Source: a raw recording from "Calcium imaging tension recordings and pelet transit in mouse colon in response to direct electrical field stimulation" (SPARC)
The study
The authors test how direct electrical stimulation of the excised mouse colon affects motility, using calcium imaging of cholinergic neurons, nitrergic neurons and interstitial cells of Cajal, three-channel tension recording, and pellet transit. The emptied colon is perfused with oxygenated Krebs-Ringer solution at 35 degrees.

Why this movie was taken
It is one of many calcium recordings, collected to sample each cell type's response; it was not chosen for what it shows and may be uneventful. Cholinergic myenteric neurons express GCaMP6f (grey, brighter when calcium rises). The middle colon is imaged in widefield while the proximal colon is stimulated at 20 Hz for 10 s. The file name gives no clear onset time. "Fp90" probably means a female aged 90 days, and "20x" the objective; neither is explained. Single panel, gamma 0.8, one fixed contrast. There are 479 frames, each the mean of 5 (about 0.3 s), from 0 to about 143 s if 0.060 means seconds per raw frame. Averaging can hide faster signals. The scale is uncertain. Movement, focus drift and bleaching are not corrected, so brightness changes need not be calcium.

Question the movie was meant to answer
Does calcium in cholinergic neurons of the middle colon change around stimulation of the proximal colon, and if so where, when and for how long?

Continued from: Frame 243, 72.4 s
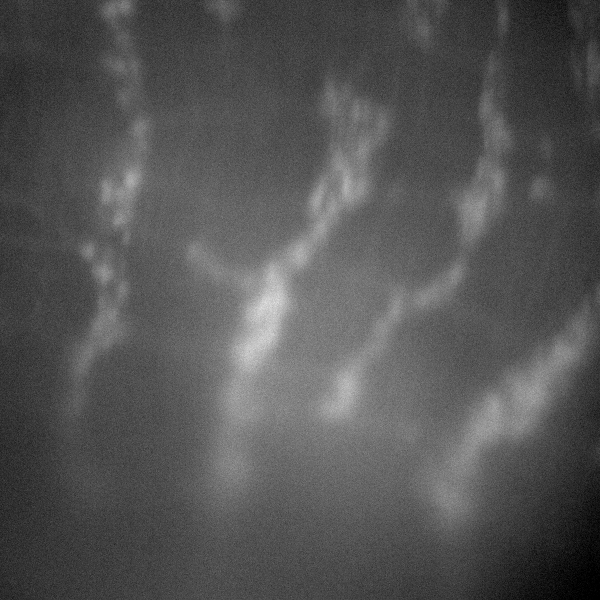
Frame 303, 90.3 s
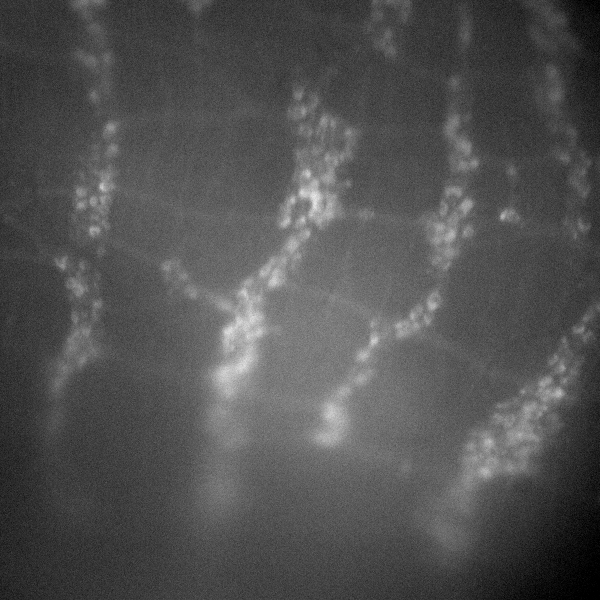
The circular muscle keeps a regular rhythm, while the cholinergic network stays mostly settled. The wall is shortest at about 76.9, 81.4, 85.9 and 89.7 s, roughly every 4.5 s, and the lower ganglia blur with the stronger strokes, as at 81.4 s. Each stroke shortens the patch along the ganglia by about 4–10%, alongside a slow sideways drift. So steady a spacing, without network calcium at each stroke, again favours pacing by interstitial cells.

When the wall is sharp, most neurons are moderate rings and the strands stay faint, so no network response returns. Single neurons do become active. A cell midway along the left ganglion is intense from about 75 to 81 s and much weaker by 90 s, while its neighbours stay moderate. A cell in the lower central swelling becomes a solid spot at about 76.0 s, having been unremarkable in similar focus at 75.1 s, and is still bright at 78.4 s. One neuron in the lower right ganglion rises from about 85 s, is intense at 86.2–87.7 s and has faded by 88.9 s. These are probably separate calcium transients lasting a few seconds, so ongoing firing is sparse and uncoordinated.

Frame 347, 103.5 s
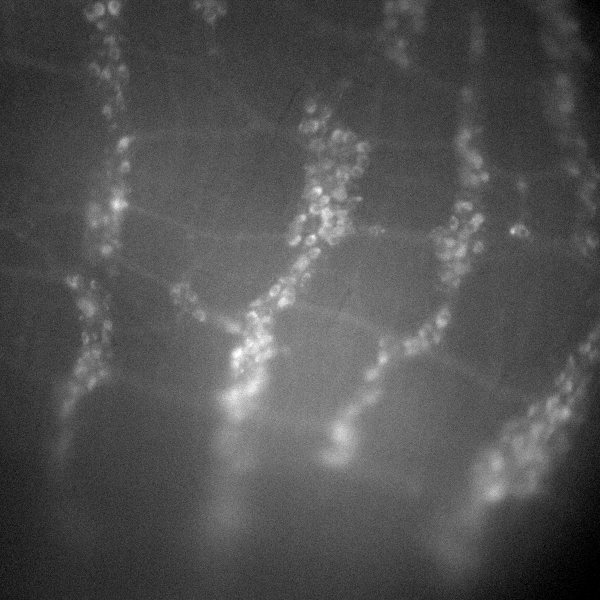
Individual cholinergic neurons fire, probably one at a time, without recruiting the network. The neuron at the upper edge of the right-hand ganglion brightens from 97.8 s, is intense at 98.4–99.3 s and is back to a moderate ring by 103.5 s. Its neighbours are resolved and steady throughout, so a calcium transient of two seconds or so fits better than focus. The cell midway along the left ganglion, already intense around 75–81 s, flares again from about 100.5 s and eases by 103.5 s. A neuron at the lower edge of the right-most ganglion, apparently the one that flared at 87 s, brightens again at 101.4–102.5 s. Repeats in the same cells suggest intrinsically active or persistently driven neurons. The strands stay faint, unlike the response near 38 s, so this is probably sporadic ongoing activity rather than a late stimulus response.

The muscle keeps cycling: the lower ganglia draw toward the upper ones and blur near 96 s, separate by 98.7 s, and are pulled again by about 100.5 s, when cells smear along the ganglia. Circular contraction remains plausible, with tilt contributing, but no stroke recruits evident widespread cholinergic activity.

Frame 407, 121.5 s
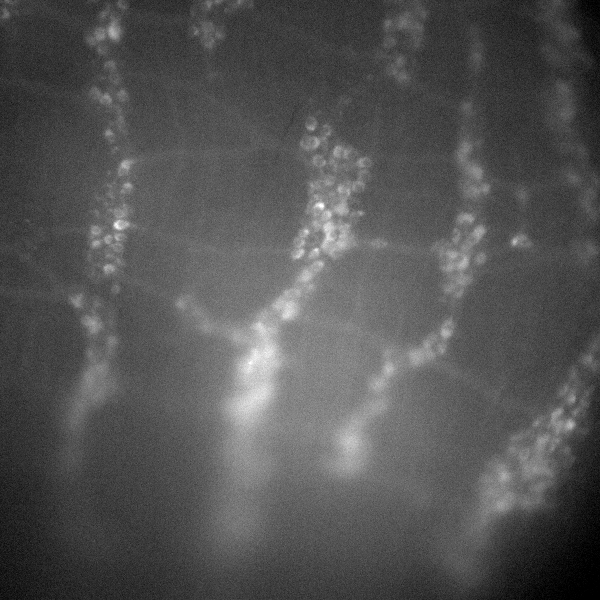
The cholinergic network stays settled, with isolated active neurons. When the lower ganglia refocus at 115.5 s and the far-right one at 109.5 and 121.5 s, cells are mostly moderate and the strands faint. Two minutes in, nothing like the recruitment near 38 s has recurred, though weak firing could be missed.

One neuron at the top of the left ganglion is an intense ring at 112.2–112.8 and 117.6–120.0 s, beside two moderate rings in the same focus, so its calcium is probably high, though unequal sensor could contribute. It slips out of the field between, and by 121.5 s it has blurred with its neighbours. The bright cell midway along that ganglion loses much of its brightness between about 104 and 114 s while the cells around it hold steady, then recovers and is intense again by 121.5 s. Repeated calcium rises therefore fit it better than excess sensor.

The muscle layers keep their rhythm, with the wall shortest near 104.7, 108.9, 112.8, 117.3 and 121.5 s and the lower regions blurring with the stronger strokes. This still fits phasic, probably paced, circular muscle activity without obvious cholinergic recruitment, although tilt or passive pull could contribute.

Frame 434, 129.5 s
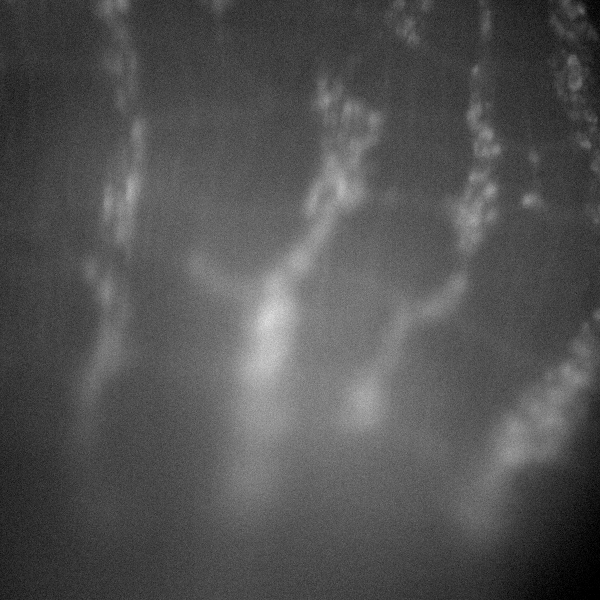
The muscle layers make two more quick strokes, while the cholinergic network stays settled. The plexus eases back until 122.7 s, is pulled along the ganglia by 124.2–125.6 s, slips back by 128.0 s, then is pulled again by 129.5 s. The 4–5 s between pulls matches the rhythm of the earlier strokes, supporting the same phasic, probably paced, drive. Each pull shortens the patch along the ganglia by about 5% while its width barely changes, so circular muscle within this field is probably contracting, even though the whole plexus is also carried along. The far-upper-right neurons sharpen as the rest blur, so the wall also tilts.

When the lower ganglia are sharp at 122.7 and 128.0 s, their cells are mostly moderate rings and the strands faint, so neither stroke brings obvious network recruitment. The intense cell midway along the left ganglion persists to 125.6 s but no longer stands out at 126.8 and 128.0 s, although its neighbours remain resolved. A prolonged or repeated calcium rise explains that better than excess sensor.

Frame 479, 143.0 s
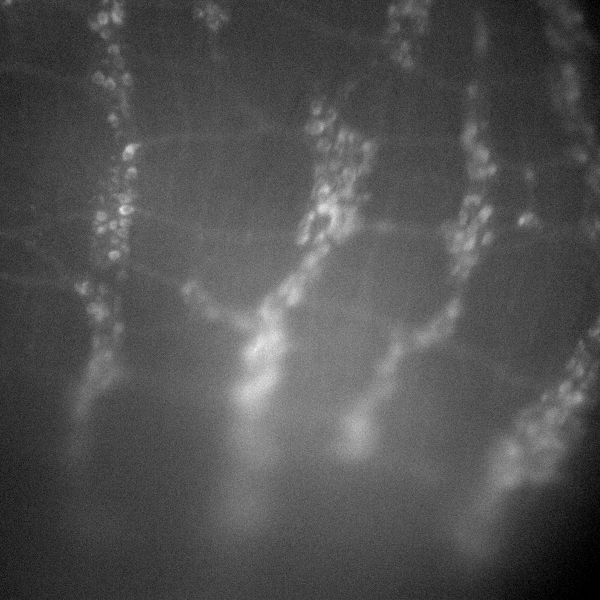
The muscle layers keep working the wall to the end of the movie, while the cholinergic network stays settled. The patch is shortest near 129.8, 134.3 and 138.8 s, 4.5 s apart, and each stroke still shortens it along the ganglia by about 5–7%. The rhythm thus ends much as it began, which supports pacemaker-driven circular muscle, with tilt adding to the alternating focus.

Even when sharp, most neurons are moderate rings and the strands faint, but three neurons flare within about two seconds of one another. The cell at the top of the right-hand ganglion, the same one that flared near 99 s, is intense from 136.4 to about 137.9 s. The cell midway along the left ganglion and the one at that ganglion's top both brighten by 138.2 s and have faded before the last frames. All three had flared before, so they are probably recurrently active neurons rather than a returning network response. A third left-ganglion cell with a process toward the central ganglion shines from 141.8 to 143.0 s, but focus leaves firing unproven.

Only the distributed response from about 37 to 48.5 s is convincing network activity. The shared timing in other colons recorded at the same rate makes the proximal stimulus its probable cause.

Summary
The myenteric plexus relays signals along the colon and drives its muscle, and GCaMP6f reports calcium in its cholinergic neurons. Until about 37 s the circular muscle shortened and lengthened the wall every 4.5 s, by roughly 6–12%, with no convincing neuronal response. By 37.1 s, and strongly at 38.3 s, scattered neurons in every ganglion and the strands between ganglia raised calcium together. Intense cells sat beside much dimmer ones, so particular neurons were recruited. The signal peaked near 40 s, stayed high to about 48.5 s and had clearly fallen by 49.7 s. Meanwhile the wall was held about 7% longer than at the start, with its rhythm reduced to a 1–2% ripple. From 50.3 s it shortened by some 15% within four seconds and sheared by about 25°, then recovered by about 68 s. The 4.5 s strokes returned from about 64 s and ran to the end. A few neurons flared singly, some repeatedly (about 55–58, 75–81, 85–88, 98–102, 112–125 and 136–138 s), but no network-wide response recurred.

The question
Yes, with limits. Calcium in cholinergic neurons of the middle colon rose once across the network, in selected neurons of all ganglia and in the connecting strands, from about 37 to 48.5 s. The 38.3 and 39.5 s frames show it best; 32.9 s, in a similar wall position, argues against focus, and 49.7 s shows the fall. Its 11–12 s length fits a 10 s train plus sensor decay. The file gives no onset time, but one more cholinergic and two nitrergic recordings from other colons, at the same labelled rate, brighten within about 0.6 s of the same moment, and in all of them the wall jumps at about 50 s. Stimulation is therefore the probable cause, and a spontaneous motor complex unlikely. Descending pathways and backfiring of orally projecting axons cannot be separated. Movement, focus and saturation prevent reliable amplitudes, and weak responses could be missed.

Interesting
1. The rhythm pauses while the neurons fire. Strokes every 4.5 s stopped as calcium rose, and the wall stayed long. In one recording of interstitial cells of Cajal from another colon, calcium transients continued about every 4 s during the same period while the wall moved about five times less. The pacemaker may therefore run on while inhibitory neurons silence the muscle. I am confident of the pause, less so of the mechanism. Imaging both cell types with local tension, with and without nitric oxide synthase and purinergic blockers, would test it.

2. Rebound after release. Strong shortening and shear began one to two seconds after calcium fell. An off-contraction fits, and the other colons jumped at the same time. Confidence is moderate, because a contraction spreading from the stimulated end could also do it. Varying train length while recording tension at both sites would separate these.

3. Repeat-firing single neurons. One right-hand neuron flared near 99 and 137 s, and one left-ganglion cell at about 75–81, 101, 122 and 138 s, without network recruitment. They could be spontaneously active or mechanosensitive. Transients are likely, their cause a guess. Longer recordings with muscle paralysed, then controlled stretch, would tell.

